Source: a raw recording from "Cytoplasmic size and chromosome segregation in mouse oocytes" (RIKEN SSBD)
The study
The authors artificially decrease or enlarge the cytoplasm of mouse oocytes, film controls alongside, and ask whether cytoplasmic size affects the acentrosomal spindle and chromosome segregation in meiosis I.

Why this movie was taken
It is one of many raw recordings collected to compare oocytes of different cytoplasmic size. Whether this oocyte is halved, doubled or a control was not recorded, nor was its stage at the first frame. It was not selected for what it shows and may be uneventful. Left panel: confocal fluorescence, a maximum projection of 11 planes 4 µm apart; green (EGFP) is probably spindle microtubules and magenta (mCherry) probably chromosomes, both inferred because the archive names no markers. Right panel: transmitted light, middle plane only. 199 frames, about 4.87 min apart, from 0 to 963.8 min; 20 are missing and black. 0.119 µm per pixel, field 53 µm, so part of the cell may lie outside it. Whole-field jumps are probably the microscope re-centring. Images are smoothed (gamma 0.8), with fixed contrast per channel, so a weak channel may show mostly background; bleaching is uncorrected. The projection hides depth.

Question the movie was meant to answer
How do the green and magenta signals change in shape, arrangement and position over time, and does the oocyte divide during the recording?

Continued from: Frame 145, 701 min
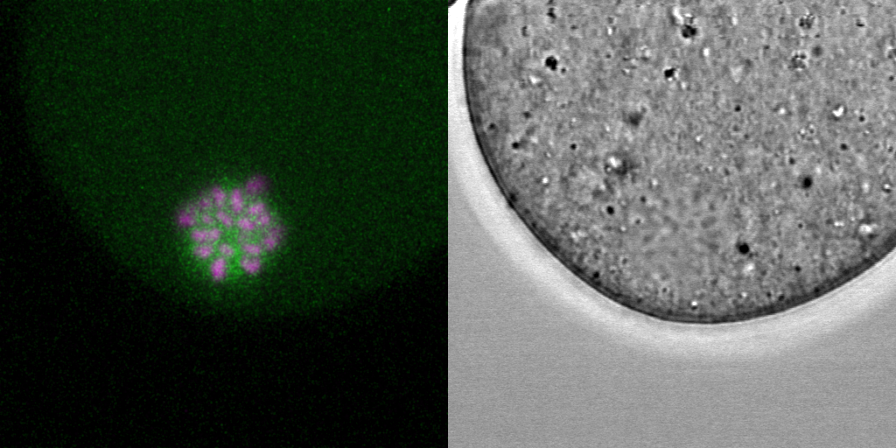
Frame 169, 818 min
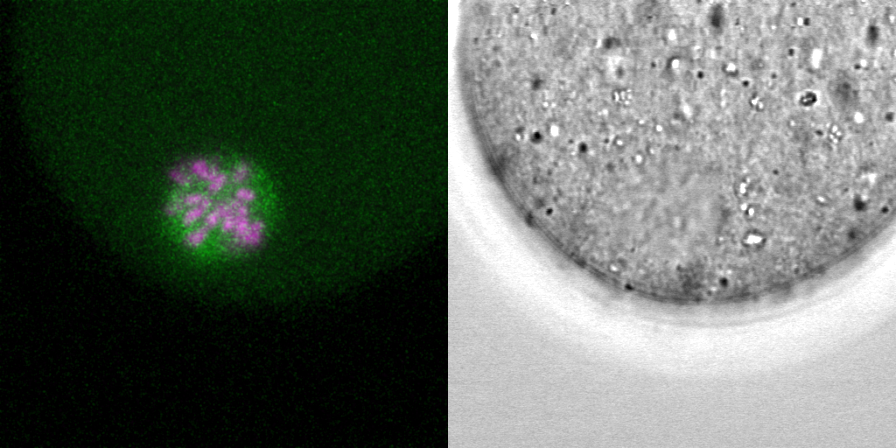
The oocyte has a bipolar metaphase II spindle and is holding it without separating chromatids, more than three hours after the bridge microtubules disappeared. The chromosome disc persists to 725 min. From 735 min it narrows in one direction while EGFP-labelled, chromosome-free halves emerge on both sides, and by 755–764 min it is a band about 11 µm long and 5–6 µm wide across a spindle about 20 µm long. The matching diameter strongly supports the earlier reading of the disc as a plate seen along the spindle axis, although some final alignment may also have occurred.

At 759 min the spindle lies roughly parallel to the nearest cortex, as is usual in metaphase II mouse eggs (PMC8448345). From 769 to 818 min the spindle looks shorter and rounder, and the chromosomes spread out again. Tilt back toward an end-on view probably explains both, perhaps as the whole cell rolls, but some loss of alignment is possible. No two separating sets emerge, consistent with APC/C being held inactive by EMI2, the usual cytostatic brake that awaits fertilisation.

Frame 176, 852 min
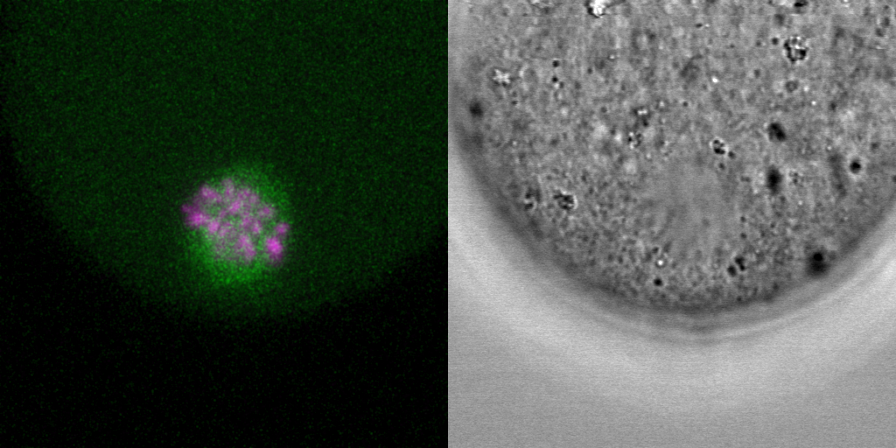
The oocyte is still holding metaphase II: its chromosomes remain in a single set, and the spindle appears to be turning rather than losing its alignment. From 818 to 837 min the mCherry bodies look spread across a rounded spindle. By 847 min they form an oblique band about 13 by 7 µm across a spindle about 18 µm long, with an EGFP-labelled, chromosome-free half on each side, and by 852 min they again fill a broad disc in a spindle that looks about 15 µm long. About 20 dyads are unlikely to lose alignment together within five minutes, so changing tilt is the better explanation. That strengthens the same reading at 779–818 min, when loss of alignment could not be excluded.

While the axis can be judged, it now points obliquely toward the nearest cortex rather than along it. Granules and the cortical edge also change in the transmitted-light plane, so cell rolling or focus drift may contribute.

One bright mCherry body stays at the plate's edge, slightly apart but roughly in line with the band at 847 min. It may be a peripheral dyad rather than an unaligned one. The spindle remains a few micrometres from the cortex, with no sign of anaphase II, consistent with continued cytostatic arrest.

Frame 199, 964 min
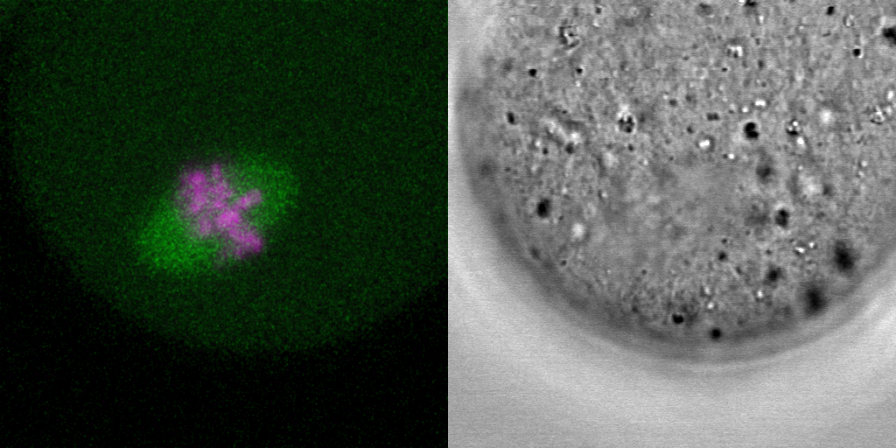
The oocyte ends the recording still holding metaphase II, about six hours after the bridge microtubules disappeared. Its dyads look spread in a short, rounded spindle through most of 852–876 min, but at 862 min the spindle is briefly seen about 19 µm long with one pole toward the cortex, before looking round again. From 886 min it lengthens in view, and by 905 min the dyads form one compact plate, about 11 by 6 µm, across an EGFP-labelled spindle about 23 µm long with two broad, chromosome-free halves. This repeated return favours changing tilt over repeated loss of alignment. No body lies apart from the plate at 905 min, so the bright peripheral one was probably aligned.

The spindle's axis swings widely: nearly perpendicular to the cortex at 862 min, nearly parallel at 905–930 min, and oblique by 964 min. Its gap to the cortex also widens from about 3–5 to 6–7 µm between 905 and 964 min while it stays more than 20 µm long, so cell rolling alone may not explain this; the spindle may be loosely anchored. The plate is looser again at 964 min, with one mCherry arm projecting toward a pole, perhaps a misaligned dyad or oblique viewing.

No separating chromatid sets are seen, as expected for cytostatic arrest without fertilisation. The oocyte therefore divided once, at meiosis I, but equal segregation was not established.

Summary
A mouse oocyte divides without centrioles: microtubules assemble around its chromosomes, become bipolar and pull homologues apart. This oocyte, about 58–60 µm wide and so probably reduced in cytoplasm, began in prophase I with an intact germinal vesicle, which broke down between 10 and 15 min. EGFP-labelled microtubules appeared among the chromosomes by 29 min, and the spindle became bipolar between about 92 and 166 min. Its bivalents, labelled by mCherry, took hours longer to align, probably while attachments matured, and formed a compact plate by 463–506 min. Meanwhile the spindle crept about 7 µm toward the cortex, side-on.

Between 506 and 516 min the homologues separated, probably through APC/C and separase. The spindle turned pole-outward, and the sets moved about 29 µm apart as a polar body was pinched off, reaching about 32 µm at 584–589 min. The midzone thinned and disappeared by 604 min. With no nucleus visible between divisions, both chromosome sets organised meiosis II spindles. The oocyte's spindle was clearly bipolar by 740–764 min and showed no anaphase II by 964 min, as expected for cytostatic arrest without fertilisation.

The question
The movie answers clearly that the oocyte divides once. The mCherry signal goes from a perinucleolar ring (0 min) to scattered bivalents (239 min), a plate (506 min), two sets (516–535 min) and a second plate (905 min). The EGFP signal goes from diffuse to a round mass, a bipolar spindle, a waisted midzone (535 min) and a new spindle in each product (604–618 min). Separate cell bodies at 618 min show division, although membrane sealing is unresolved.

Position is partly answered: the chromosomes came from about 18 to 10–11 µm from the nearest cortex before anaphase, but cell rolling and projection could contribute. Equal segregation cannot be judged, because chromosomes cannot be counted reliably. The cell's size suggests the halved class, but one cell of unrecorded class cannot show an effect of cytoplasmic size.

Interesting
1. The spindle lies parallel to the cortex at metaphase I and swings to point one pole outward within about 15–20 minutes of anaphase, as the cortex protrudes. Parallel and pole-first arrangements have both been reported for meiosis I (PMC6168559). I am fairly sure of the turn, less of how much is cell rolling. The polar body, about 23 µm across once round, is about 40% of the oocyte's diameter, a normal proportion (PMC7341875), so asymmetry was kept despite the small cell. Full-volume imaging with actin labelling, across oocyte sizes, would test both.

2. The polar body builds its own spindle and holds a neat bar of chromosomes by 604–608 min, while the oocyte shows a ring. By 628–647 min that bar has scattered along an elongated spindle, while the oocyte's dyads gather into a disc. Alignment may be unstable without the oocyte's cytoplasm. The scatter is clear; rotation could explain part of it. Following polar bodies in 3D would help.

3. Bivalents lie apart at the spindle's flanks for hours: one on the inner flank at about 219–253 min, and one or two on the cortex-facing flank from about 336 to 497 min, so probably not all the same one. None is apart at 506 min, within ten minutes of anaphase. The spindle checkpoint may have waited, although rare misaligned bivalents do not usually block anaphase in mouse oocytes (PMC3898714). Confidence is low, because identity was not tracked. Kinetochore and Mad2 labelling, or checkpoint inhibition, would test this.

